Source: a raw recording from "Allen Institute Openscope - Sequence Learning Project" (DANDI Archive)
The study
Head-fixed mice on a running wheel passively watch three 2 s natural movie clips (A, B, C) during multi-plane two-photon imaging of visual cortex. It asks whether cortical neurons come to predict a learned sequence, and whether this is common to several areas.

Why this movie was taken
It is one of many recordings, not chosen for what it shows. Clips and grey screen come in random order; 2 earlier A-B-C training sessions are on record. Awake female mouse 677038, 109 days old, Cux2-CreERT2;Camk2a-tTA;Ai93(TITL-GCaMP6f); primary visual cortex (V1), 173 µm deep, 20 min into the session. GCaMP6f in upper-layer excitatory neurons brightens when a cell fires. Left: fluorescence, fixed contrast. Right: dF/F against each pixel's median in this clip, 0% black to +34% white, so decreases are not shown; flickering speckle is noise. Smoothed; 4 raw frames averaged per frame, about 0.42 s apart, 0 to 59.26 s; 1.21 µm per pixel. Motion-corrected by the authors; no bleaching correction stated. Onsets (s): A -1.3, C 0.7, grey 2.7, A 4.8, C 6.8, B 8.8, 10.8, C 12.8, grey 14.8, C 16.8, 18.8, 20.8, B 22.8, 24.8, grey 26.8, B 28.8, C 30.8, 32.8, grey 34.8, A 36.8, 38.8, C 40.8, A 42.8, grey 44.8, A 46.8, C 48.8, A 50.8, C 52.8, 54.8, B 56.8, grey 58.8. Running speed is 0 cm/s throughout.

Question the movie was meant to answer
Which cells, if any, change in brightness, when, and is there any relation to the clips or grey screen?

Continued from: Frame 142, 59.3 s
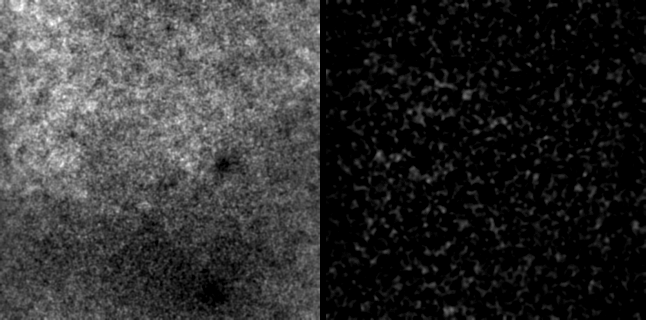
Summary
Layer 2/3 excitatory neurons in V1 combine visual drive from layer 4 with local and feedback input, and GCaMP6f reports the calcium that enters when they fire. Through the minute, firing stayed sparse: small, changing sets of cells brightened, usually for one or two 0.42 s steps, as expected of short bursts with fast calcium clearance.

Several cells returned at fixed clip phases. A lower-left corner soma fired 1.0–1.5 s into all seven As, usually with an upper soma. A bottom-edge cell flashed 0.2–0.3 s into three As (5.0, 37.0, 47.1 s). A lower-left cell fired 0.7–1.0 s into all six Bs, and a right-edge source joined each B with variable strength. A neuron cut by the top edge fired at about 0.4–1.4 s in C, and an upper-left soma joined it in three Cs (13.4, 31.5, 55.5 s). Many others fired without a clear clip rule, including in grey (4.2, 35.7, 46.2 s). Field brightness also followed the clips, typically lifted in mid-B and early C and dim through most of A. By 59.3 s, early in grey, no cell fired clearly.

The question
Largely answered. Individual cells clearly brighten, and some are tied to clip content. The top-edge neuron was up in eleven of twelve Cs and at most weak in the other (52.8 s onset), and did not clearly fire in A, B or grey; the source strong at 28.6–29.0 s is another cell about 80 µm away. The corner cell was up in seven of seven As, weakly in the last, and the upper cell clearly in four. The B cell was up in six of six, sometimes weakly. Shuffling the clip order did not reproduce these four matches, though the cells and phases were chosen from the same data. Independent support comes from the same field days later: the corner and upper cells fired again about 1.0–1.8 s into A, and in one session the lower-left cell 0.7–0.9 s into some Bs. Sparse, stably timed episodes of variable gain are known in mouse V1 (PMC8397750). No onset burst or clear prediction signal appeared, and no cell was reliably grey-driven.

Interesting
1. The corner and upper A somata, far apart in the field, overlapped in time in the first four As, but the upper cell was weak or absent in the last three while the corner cell still fired. They may share a preferred feature but differ in threshold or inhibition. Moderately likely; test with many A repeats, receptive-field mapping and trial-by-trial correlations.

2. Two sources about 40 µm apart on the right edge behave differently. One was up in all six Bs (saturated at 24.4 and 25.6 s) and once in C (31.5, 32.4 s); the other fired in two greys (3.8, 35.7 s) but not in the others. The first is probably B-driven; the second may be spontaneous, state-dependent or weakly driven by clip offset. Low confidence for the second; test with many grey periods and pupil size.

3. The whole field brightened and dimmed by a few per cent although the mouse never ran. Clip and phase explained about 60% of this, against about 24% for shuffled clip order, and much the same time course appeared in later sessions and in another mouse's lateromedial area. The change was nearly equal in dim and bright tissue, which favours stray screen light. Reliable, visually driven neuropil responses (PMC5519560) may contribute; random focus drift cannot be the main cause. Test by recording with the laser off while the clips play, and with a calcium-independent fluorophore.

